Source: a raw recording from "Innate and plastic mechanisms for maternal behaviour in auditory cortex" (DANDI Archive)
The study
Isolated mouse pups emit ultrasonic distress calls, and pup-naive virgin females can come to retrieve pups while co-housed with a mother and litter. The authors imaged calcium in excitatory or inhibitory neurons of female auditory cortex during tones, recorded pup calls and tempo-morphed calls, to ask how much call sensitivity is innate and how experience and oxytocin shape it.

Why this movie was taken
It is one of many recordings from co-housed virgins, tested for retrieval every 12 hours and imaged at stages including baseline, first retrieval and 24 h later. This is mouse NV28 (C57BL/6), 24 h after first retrieval. Two-photon imaging in vivo shows a calcium indicator (type not recorded) in inhibitory neurons; cells brighten as calcium rises with firing. Prototypical calls, with the most common inter-syllable interval, were played (session name lists 71b, j6a, 61f); sound times are not stored. One grey panel, 232 frames, 0.256 s apart, 0-59.14 s; an excerpt (raw frames 252-485 of 1220). A 3-frame running mean (0.8 s) and slight smoothing blur fast changes. Contrast is fixed; motion and bleaching are uncorrected. Scale not recorded; the picture may be rotated or mirrored.

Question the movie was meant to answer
Do inhibitory neurons in this field change brightness while prototypical calls are played, and if so which cells, when and how strongly?

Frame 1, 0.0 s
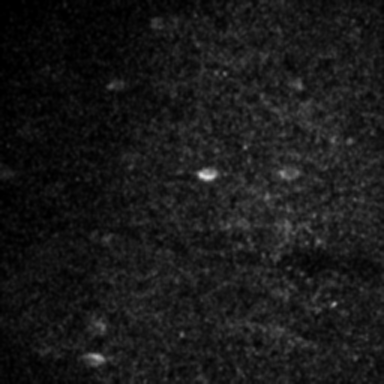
This is a thin optical plane through the auditory cortex of a living virgin female mouse, 24 h after she first retrieved a pup, with a calcium indicator confined to inhibitory neurons. In cortex generally, these GABA-releasing cells are a sparse minority. Pup calls reach them through thalamic and local excitatory inputs; their spikes open voltage-gated calcium channels, calcium binds the indicator, and the soma brightens, then dims over a second or so as pumps clear the calcium. Their output sets when, and to which call rhythms, nearby excitatory cells fire, and other work suggests that experience and oxytocin shift this balance. The recording asks which of them respond to calls at the prototypical rhythm.

At the start, only a handful of somata stand out from a faint mesh, probably labelled dendrites and axons. The brightest cell, near the middle, has a strong cytoplasmic crescent around a dimmer interior, as expected if the indicator is largely kept out of the nucleus. A neighbour at the same level shows a weaker ring, and a cell far from both is moderately bright. One frame cannot separate high calcium from high indicator expression, so the central cell may be active or simply well labelled; this is a starting reference, not a response.

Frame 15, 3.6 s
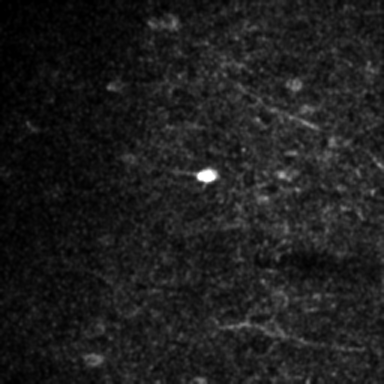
The central inhibitory neuron has probably gone through a burst of firing. Its soma brightens slowly at first, then steeply from about 1.8 s, and by 3.1 s is at the top of the display range, so the peak is hidden and the dimmer interior can no longer be resolved. A process leaving one side grows clearer and a stubby second one appears, as expected if calcium rises in the proximal dendrites too.

A ring-shaped cell on the far side of its neighbour lights up earlier, near 1.3-1.8 s, and has faded by 3.6 s, so these cells do not follow one shared time course.

Some of this may be tissue moving through the focal plane: long, thin neurites come into view away from the central cell, a second ring appears beside a distant soma, and a bright crescent elsewhere becomes a ring. Movement could mimic the brief cell and inflate the central rise. Without sound times, neither can be tied to a call.

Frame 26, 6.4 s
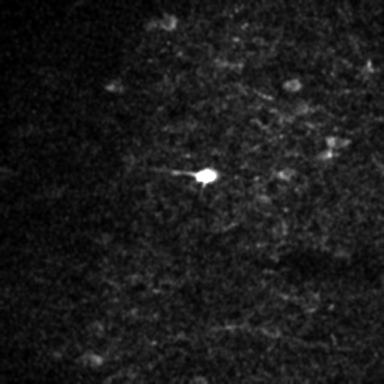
The central inhibitory neuron keeps its calcium high, which suits continued firing better than the single burst I proposed, although a slow indicator or a very large peak could also hold it there. Its soma stays at the top of the display range throughout, so any rise, plateau or partial decay is hidden. By 6.4 s its two proximal processes are brighter and can be followed farther from the soma, perhaps because calcium is building up in the dendrites.

Several other somata brighten with it. The ring-shaped neighbour climbs to about one and a half times its starting level near 5.6 s before falling back, and two other somata, on either side of the central cell, rise by roughly half over 4-6 s. A shared drive, such as a sound or arousal, could do this. The tissue is probably also shifting in depth, however: two long neurites far apart are clearest near 4.1 s and have largely faded by 6.4 s, and the background brightens with them, so a denser layer may have entered the plane.

Two adjacent soma-like bodies beyond the neighbour appear near 4.3 s, dim by 5.6 s and brighten quickly again to 6.4 s. Such flickering suits movement, so they are only candidates for new activity.

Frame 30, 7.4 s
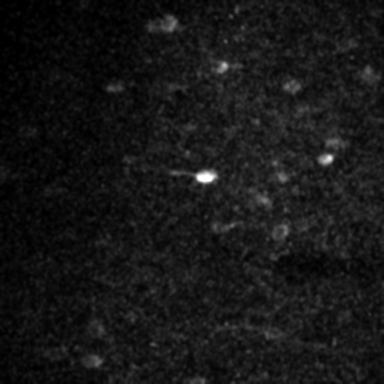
The brain is probably moving in depth under the microscope, so the imaging plane is now cutting through different parts of these inhibitory neurons. Over about one second, fine neurites fade across much of the field while other structures appear: a thin process far from the central cell gains a bright soma-like body, and a ring-shaped soma sharpens on the other side of the central cell. Such widespread exchange of structures is hard to explain by calcium alone.

The adjacent pair diverges. One cell fades while its partner becomes a compact, bright oval, as expected if they lie at different depths, although real firing in the partner could add to its brightness. This weakens my earlier suggestion that both were newly active.

The central neuron's saturated area shrinks, its short process nearly disappears and its longer one dims. Falling calcium would do this, but so would a plane leaving the widest part of the soma, so its earlier dendritic brightening is also weaker evidence for calcium build-up.

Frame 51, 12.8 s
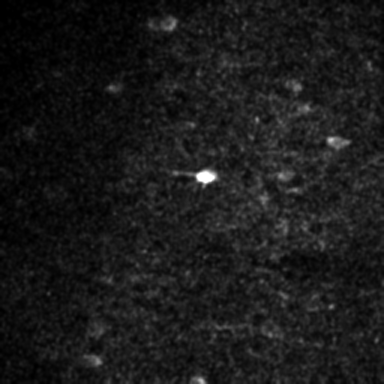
The cortex has probably moved back toward its earlier depth, so the shift at 7.4 s looks like a brief excursion rather than a wave of activity. By 8.2 s the compact oval cell has lost most of its brightness while its partner is clear again, and the soma-like body on the distant thin process has gone. These changes happen together, which favours movement over separate calcium transients; the oval returns weakly near 10-11 s and is nearly gone at 12.8 s.

The central inhibitory neuron still holds high calcium about 10 s after its steep rise. Its saturated core grows to 9.7 s, shrinks near 10-11 s and is larger again by 12.8 s, when the stubby process is also clear. The oval's tapered partner follows much the same course: it roughly doubles to a peak near 9.5 s, dims, and brightens again at 12.8 s. Two cells with separate inputs could be driven together, but a plane drifting in and out of both is simpler. Renewed firing may still have topped up the central cell's calcium, and such persistence suits tonic or repeated firing better than one decaying transient, although strong labelling may contribute. Nothing here identifies a call response.

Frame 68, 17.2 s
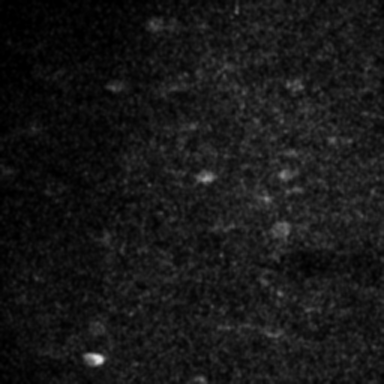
The central inhibitory neuron is probably losing calcium after its firing slowed or stopped, but the imaging plane shifts just as the fall begins. Its long process vanishes near 14.1 s while the soma is still saturated, as a tapered cell beyond the neighbour fades and a ring-shaped soma sharpens. The central soma leaves the top of the display range between 14.6 and 14.8 s, dims to 15.6 s, pauses to 16.4 s and dims again by 17.2 s, to about half its starting brightness. Its ring-shaped neighbour remains visible throughout, so focus loss alone is a poor explanation.

As that cell dims, a soma far from it brightens steadily from about 14.8 s and has roughly doubled by 17.2 s. A dim soma beside it changes little, which favours a calcium rise in that cell.

A slow depth drift remains a serious rival. In a pair of touching somata elsewhere, the brighter one turns from a ring into a filled cap and fades by 15.6 s, as expected if the plane slides off the cell. The same drift could lower the central cell and bring more of the distant one into focus. Staggered inhibitory activity is therefore plausible but not shown, and its relation to the calls remains unknown.

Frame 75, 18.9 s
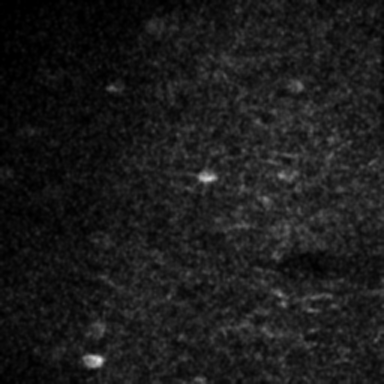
The cortex is probably rocking in depth again, and this explains most of the change better than new inhibitory firing. The ring-shaped soma beyond the neighbour blurs by 17.7-17.9 s, is sharp again at 18.4-18.7 s and is almost lost at 18.9 s, too fast and too repeated for a typical calcium transient. The central neuron runs opposite to it, brighter when the ring is lost and dimmer when it is sharp, as expected if the two somata lie at different depths. At 18.9 s fine neurites also appear across much of the field, including several around the central soma.

The last dimming step at 17.2 s was therefore probably partly focus. Still, the central cell stays below its earlier saturation throughout these swings, so lower calcium remains likely.

The distant soma dims by about a fifth to 18.4-18.7 s and is fully back by 18.9 s, in step with the central cell, while its faint companion becomes clearer. A dip shared by two far-apart cells and reversed within a second suits movement better than calcium. No call response can be assigned.

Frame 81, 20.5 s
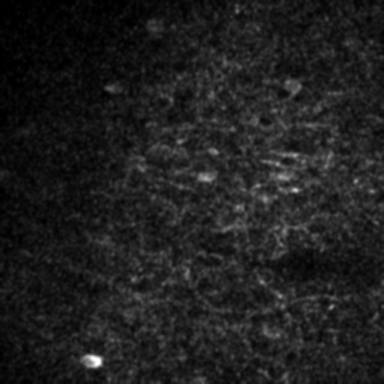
The cortex is probably drifting to a depth not sampled in the last few seconds, and the imaging plane is entering a layer rich in inhibitory neurites. From about 19.7 s, thin, nearly parallel processes flanking the ring-shaped neighbour sharpen steadily, and by 20.5 s many more are visible across the middle of the field, with a small compact body beside the central neuron. Shared input could raise calcium in many dendrites, but the faint companion of the bright distant soma vanishes over the same period, which favours movement.

The central neuron brightens again at 19.2-19.5 s, when only its brightest spot reaches the top of the display range and the soma as a whole is about half as bright as in its first bout. It then dims from 20.0 s as the neurites emerge, and this dimming is probably largely focus.

The distant soma changes most. It brightens by more than a third between 18.9 and 19.5 s, reaching the top of the display range, and has eased only slightly by 20.5 s. It holds up while the central cell halves, which fits renewed calcium entry, but its jump begins together with the central rise and the neurites, so a more favourable depth could supply part of it.

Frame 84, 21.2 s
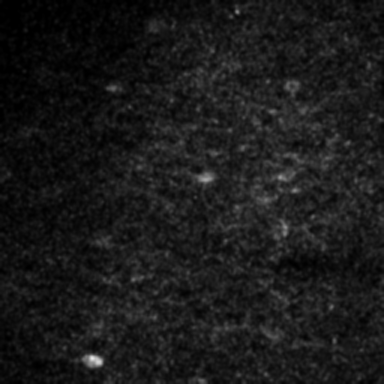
The brain is probably moving again, carrying the imaging plane out of the neurite-rich layer it entered by 20.5 s. The parallel processes flanking the ring-shaped neighbour are still sharp at 20.7 s, weaken by 21.0 s and are nearly gone by 21.2 s, while branched processes elsewhere shrink to one short, curved segment. Over the same interval, a far soma changes from a tapered body to a small ring. Losing fine processes while a soma gains a clear outline suits a new optical section better than a shared fall in calcium.

The central inhibitory neuron barely changes, staying well below its earlier saturation. If the tissue is nearing its previous depth, I probably gave focus too much weight at 20.5 s, and some of that dimming reflects lower calcium; a third, unsampled depth would also fit.

The distant soma remains the brightest cell but dims modestly by 21.2 s, which could be calcium clearance or focus. Neither change can be tied to a call.

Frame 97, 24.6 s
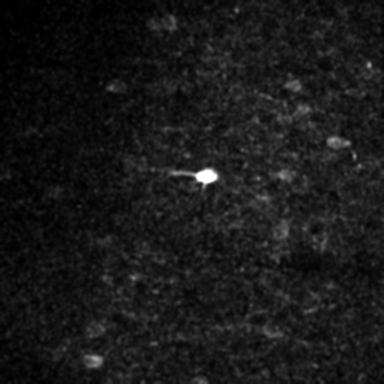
The central inhibitory neuron has probably begun a second period of strong firing. Its soma brightens by 21.8 s and stays at an intermediate level to 23.6 s, then rises steeply to the top of the display range by 24.1 s and remains there at 24.6 s. Its ring-shaped neighbour changes little during the first step, which favours calcium entry over a general focus shift. The long process appears by 21.8 s but is nearly lost at 23.0 s while the soma stays bright, so movement in depth still affects how much dendrite is visible.

The steep step is less certain, because a tapered soma beyond the neighbour emerges at 24.1 s as well, probably through another depth change. Even so, the return to saturation suits repeated bouts of activity.

The distant soma does not simply fade as the central cell brightens. It dims to about 22.8 s, brightens by roughly a third at 23.6-23.8 s, just as neurites reappear and the central cell begins its steep rise, and then falls again. That rebound probably reflects depth, although a brief burst would fit too. The two cells are thus opposed only in part, and without sound times neither course can be assigned to a call.

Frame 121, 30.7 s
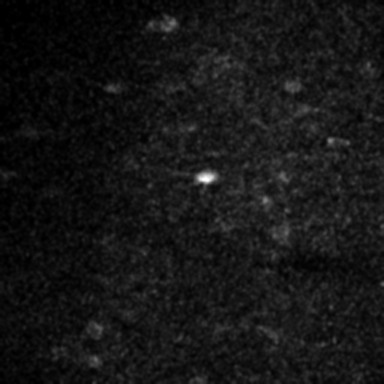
The central inhibitory neuron probably keeps firing at a lower or fluctuating rate after the peak of its second bout. It loses much of its saturated area by 25.6 s, partly regains it by 26.6 s, stays bright to 29.7 s and is dimmer again at 30.7 s, though still far brighter than any other cell. This peak is therefore shorter than the first, but calcium has not returned to its starting level.

Depth movement probably accounts for part of both drops. The first coincides with fading of the tapered soma and the long process, and the last with weakening of the ring-shaped neighbour as a thin part of the tapered soma reappears. At 29.7 s, however, the central cell is bright while the tapered soma is absent, so its brightness does not depend on that plane.

The distant soma dims gradually, mostly before its companion becomes a clear ring at 29.7-30.7 s. Slow calcium clearance fits the early decline; focus may add to the later part. Neither course can be tied to calls.

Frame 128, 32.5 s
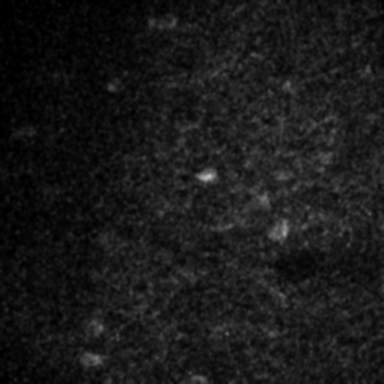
The cortex is probably swinging in depth again, and this explains the central inhibitory neuron's sudden dimming better than a stop in firing. Its soma regains a larger saturated core by 31.2 s, with the long process clearer, so the dip at 30.7 s was brief and is weak evidence for a lower firing rate. It is still saturated at 31.7 s, drops sharply by 32.0 s, is dimmest at 32.3 s and partly recovers by 32.5 s.

That drop is faster than its earlier declines and coincides with an exchange of structures. The ring-shaped soma beyond the neighbour sharpens by 32.0 s as the central cell dims, then smears into a tapered body as it recovers, the same opposition seen near 18.9 s. A short process and a transient soma-like body are also lost. Inhibition of the central cell or calcium clearance could add to its fall, but neither is needed.

The ring's brightening is therefore not a convincing response, to calls or otherwise.

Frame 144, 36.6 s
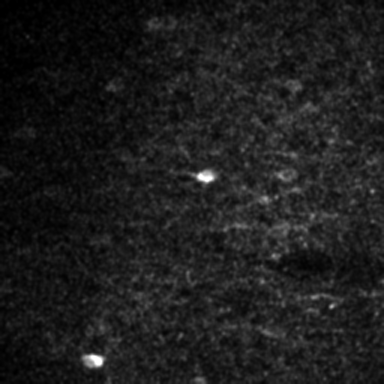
The distant inhibitory neuron has probably begun a second bout of firing. Its soma brightens sharply between 32.5 and 33.3 s, strengthens further by 35.3 s and remains bright at 36.6 s, about three times its level at 32 s, while its companion stays dim. The ring-shaped soma beyond the neighbour is clear at 34.6 s, largely lost at 35.3 s, returns at 35.8 s and loses its outline again at 36.6 s. The distant soma stays bright through these quick depth swings, so calcium entry explains its rise better than they do. A slower drift is harder to exclude: the brighter of the two touching somata elsewhere fades over the same seconds, as it did when the distant cell first brightened near 15 s.

The central neuron stays below its earlier peak until 35.8 s despite the same swings, so my 32.5 s note probably gave its calcium loss too little weight. By 36.6 s part of it is saturated again and its long process is clear, consistent with renewed firing, but parallel neurites emerge at the same time, so depth may contribute.

Both cells are now bright together, so their activity is not strictly opposed. Neither rise can be tied to a call.

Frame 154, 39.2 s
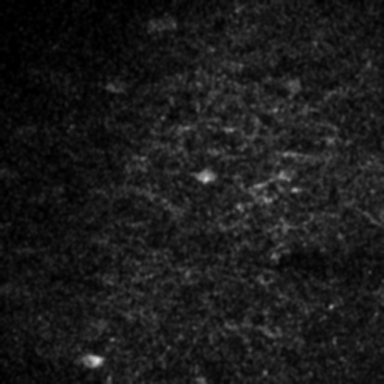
The cortex is probably drifting slowly in depth, carrying the imaging plane away from the middle of several inhibitory somata and into a neurite-rich layer. Processes around the ring-shaped neighbour sharpen from 37.1 s. The neighbour itself loses its hollow outline by 37.9-38.4 s and is a small irregular body at 39.2 s, with a thin process leading toward it that may be its dendrite. Until now this cell has been a useful focus reference, but its shape change makes it unreliable here.

The central neuron dims progressively, mostly after 37.4 s, to well below saturation. Its soma now lacks the dimmer interior seen at 17.2 s and is brightest at one edge, as expected if the plane cuts cytoplasm beside the nucleus. Calcium clearance could also produce this two-second decline.

The distant soma is brightest near 37.4 s and then declines just as steadily, losing more than a third of its brightness by 39.2 s, slightly more than the central cell does. The joint decline could reflect shared depth drift or two fading bouts; neither indicates a call response.

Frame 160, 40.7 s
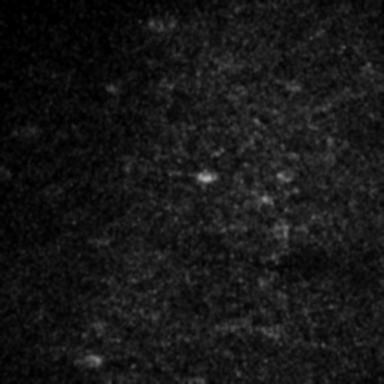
The cortex has probably drifted back toward the middle of these inhibitory somata, giving a better view of how much calcium the central neuron has lost. The neurite-rich layer fades from about 39.7 s and is mostly gone by 40.2 s. Meanwhile, the neighbour changes from an irregular body back to a hollow ring, and the central cell regains a cytoplasmic crescent around a dimmer interior, with its long process reappearing.

Although its soma and process are back in section, the central cell stays well below saturation and is about a quarter dimmer than at the start of the recording. This makes reduced calcium, as its third bright phase ended, a larger part of the earlier decline than I allowed at 39.2 s. The plane may still differ from the one at 36.6 s.

The distant soma keeps losing brightness, halving again between 39.2 and 40.7 s, and becomes crescent-like. Calcium clearance fits, but its faint companion becomes clearer around 40.2 s, so focus probably contributes. Neither decline can be timed against the calls.

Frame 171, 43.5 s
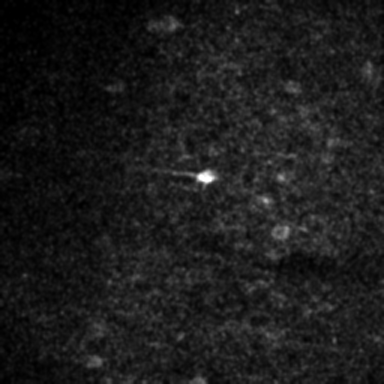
The central inhibitory neuron has probably begun a fourth period of strong firing. Its soma stays near its 40.7 s level until 41.7 s, starts brightening at 42.0 s, rises steeply to 43.0 s and is largely saturated by 43.5 s. At 43.0 s its dimmer interior can still be made out inside a much brighter rim, so the plane is probably still cutting near the nucleus, as it did at 40.7 s. That favours calcium entry over a change of section. The long process brightens with the soma from about 42.5 s and the stubby one appears, as expected if calcium also rises in the proximal dendrites.

Depth still shifts: the hollow neighbour shrinks to a small spot by 43.5 s while another nearby soma sharpens into a complete ring, so focus may have enhanced the later part of the rise and exposed more dendrite.

The distant soma keeps dimming, consistent with calcium clearance or focus, so the two cells diverge again. Without sound times, this bout cannot be called a response to calls.

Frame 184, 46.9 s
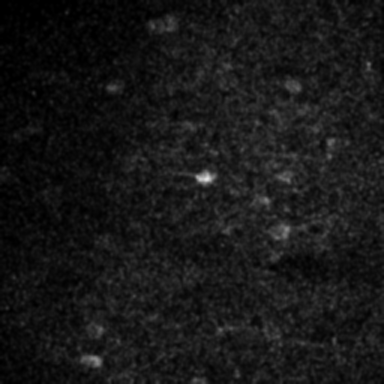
The central inhibitory neuron probably keeps its calcium high through most of this interval, while a brief depth swing takes its bright soma out of section. The soma is still saturated at 44.0 s, drops abruptly by 44.5 s, partly recovers by 45.1 s and is near saturation again at 45.8-46.3 s. At the low point the neighbour nearly vanishes and the ring-shaped soma beyond it is sharpest. A compact oval soma then brightens at 44.8-45.6 s, near where one flashed at 7.4 s, and is gone by 46.1 s as the ring loses its outline. Movement explains this exchange of four cells better than calcium being cleared and reloaded within about a second, although a short inhibitory pause in the central cell, or a brief burst in the oval one, could add to it.

By 46.9 s the central soma is dimmer again, with brightness concentrated along one edge and a fainter long process. This fourth bout may be fading, but focus could also contribute.

The distant soma brightens modestly by 46.3 s and stays so, possibly renewed firing; its companion and another far soma also become clearer, so depth is a strong alternative. Neither change can be linked to a call.

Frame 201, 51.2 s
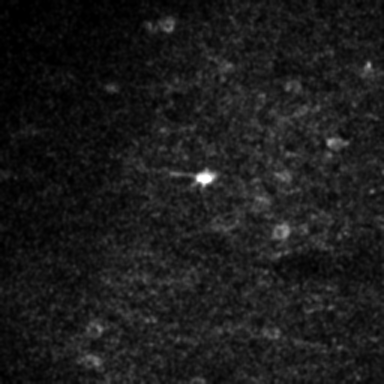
The central inhibitory neuron probably fires strongly again, or its fourth bout resumes after a lull, so my suggestion at 46.9 s that this bout was ending looks premature. Its soma is still fairly dim at 47.6 s, brightens by 48.4 s, reaches the top of the display range by 49.7 s and stays there to 51.2 s. The long process strengthens with it, and by 51.2 s several short processes radiate from the soma, consistent with calcium rising in the proximal dendrites.

Depth movement probably adds to this rise: the tapered soma beyond the neighbour emerges by 49.2 s, a section that has repeatedly gone with a brighter central cell. The neighbour itself changes little, and the central brightening begins before the tapered soma is prominent, so calcium entry remains likely.

The distant soma dims, mostly by 49.2 s, while its companion sharpens into a ring at 51.2 s; calcium clearance and refocusing both fit. Neither course can be tied to calls.

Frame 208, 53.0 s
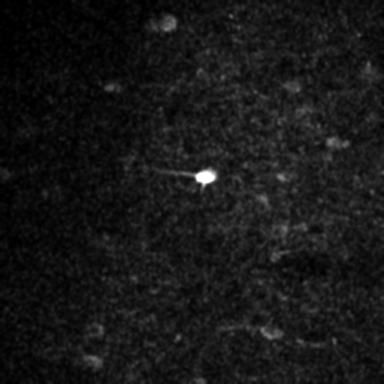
An inhibitory neuron well away from the central cell, whose soma has shown no earlier rise, has probably fired a brief burst. Its soma is a faint ring at 51.2-51.5 s, brightens abruptly at 51.7 s, peaks near 52.2 s at about two and a half times that level and fades more gradually to 53.0 s. A long process on each side suggests a bipolar shape. Both were already faintly visible; one brightens by about half at the peak, while the other lights up only close to the soma, so calcium probably rose mainly in the soma and nearest dendrite. This fast rise and slower decay is what a calcium transient should look like, and it is the clearest brief one so far.

Depth movement is still a rival explanation: another ring-shaped soma between this cell and the central one largely disappears from 51.7 to 52.2 s. However, the tapered soma changes little over the rise, and the bipolar cell dims while its processes stay in view, so focus alone fits less well.

The central neuron stays saturated, with a larger core and some short processes lost as one lengthens, so its bout continues with a change of section. The brief transient could be a call response, but without sound times it could equally be spontaneous.

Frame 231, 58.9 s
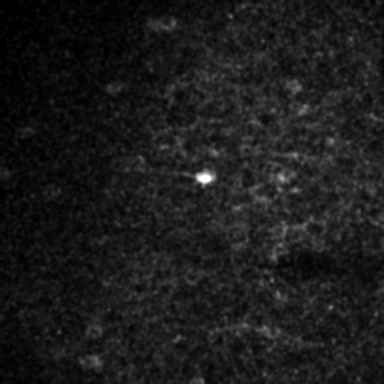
The central inhibitory neuron probably keeps firing through most of this interval. Its soma stays saturated to 57.9 s while the tapered soma beyond the neighbour is nearly lost at 55.8 s and returns by 56.8 s, so its high calcium does not depend on one section. By 58.9 s its core is smaller and its long process fainter, but neurites emerge across the middle of the field as they did near 20.5 and 38 s, so depth drift may explain this better than the bout ending.

The bipolar cell's soma is back at its level before the flash by 54.0 s, about two seconds after the peak, consistent with calcium clearance. Its thin processes remain traceable to 58.9 s at about the brightness they had before the flash, so the plane still runs along this cell. A soma that brightens and fades while its processes stay in section supports a real transient.

Overall, the central neuron gives the strongest evidence of activity, in prolonged, repeated bouts not shared across the field. Whether calls drive them cannot be decided without sound times.

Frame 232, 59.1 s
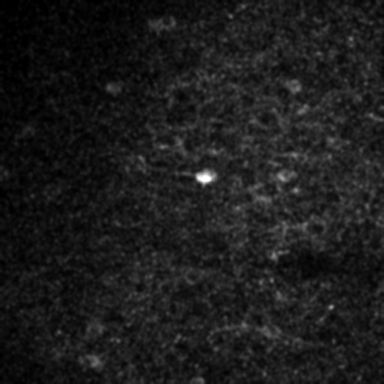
The central inhibitory neuron still holds high calcium as the recording ends, so its last bout is not seen to finish. In this single 0.26 s step its soma keeps a saturated core of similar size, and its long process and stubby one both remain. The core now lies more along one side, with a dimmer region opposite, which probably reflects a plane edging toward the nucleus rather than calcium moving within the cell.

The neighbour supports that reading: it changes from an irregular bright body toward a hollow ring, as it did near 40 s when the cortex drifted back toward mid-soma depth. The nearby neurites remain, some slightly fainter, so any return is only beginning, and the running average makes so small a step weak evidence.

This fits the 58.9 s suggestion that focus, more than falling calcium, shrank the central core. No new cell becomes active, and the link to calls stays open.

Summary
Inhibitory neurons in auditory cortex receive sound-driven excitation and release GABA, shaping when nearby excitatory cells fire. Spiking admits calcium, so the indicator reports activity slowly and indirectly. The central neuron probably fired in prolonged, repeated bouts: it rose steeply after 1.8 s, stayed high to about 14 s and was dim by 17.2 s. It rose again from 21.8 to 24.1 s and stayed mostly bright until about 32 s. Further bright phases came near 36.6 s, from 42.0 s and from 48.4 s to the end, with dips partly due to movement. A distant soma rose from about 15 to 19.5 s and from 32.5 to 37 s, fading over several seconds each time. A bipolar-looking cell flashed at 51.7-52.2 s. At 4-6 s the neighbour and two other somata brightened together by roughly half, as neurites and background also brightened. The cortex moved repeatedly in depth, notably near 4-7, 14, 18-21, 32, 37-40 and 44.5 s, swapping somata and neurites in the plane.

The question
The movie answers this partly. Some inhibitory neurons probably did change calcium, but slow depth drift accounts for an uncertain part. One of two touching somata, which comes and goes as if by focus, tracks the central cell (correlation 0.75) and opposes the distant one (-0.67). Depth alone is not enough: at similar brightness of that soma, the central cell still varies nearly threefold. In similar neurite-rich sections, the central cell is far brighter at 37.1 than at 20.7 s, and the distant cell is far brighter at 37.6 than at 59.1 s. The central cell's peaks exceed the display range, so response size cannot be measured. The bipolar cell's flash is moderately secure. Whether calls drove any of this is not answered: sound times are missing. The joint brightening at 4-6 s is the only candidate shared event, and movement could explain it.

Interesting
The central neuron's calcium stays high for up to about 12 s, longer than a typical single transient. This could mean tonic firing set by arousal or locomotion, or unusual calcium buffering. I am fairly sure of the repeated bouts, not of their cause. Cell-attached recording, with running and pupil tracking and silent periods, would test this.

The distant neuron tends to be bright when the central one is dim. The same opposition, with the same link to the touching soma, recurs in another recording of this field (rec_15980831), so shared depth drift or brain state explains it better than mutual inhibition. In visual cortex, correcting depth motion substantially changed how VIP-cell signals related to running (PMC7318612). A structural reference channel and a volume stack would separate these.

The brief cell seems bipolar; most bipolar calretinin cells tested in mouse cortex were VIP-positive, and VIP cells as a group disinhibit (PMC6098074). Its identity is a guess; post-hoc VIP staining would test it.

In co-housed virgins, photometry in auditory cortex found call responses falling 24 h after first retrieval, perhaps through inhibitory plasticity (PMC8387235). This recording is from that stage, so repeated calls with logged onsets could ask whether these cells take part.

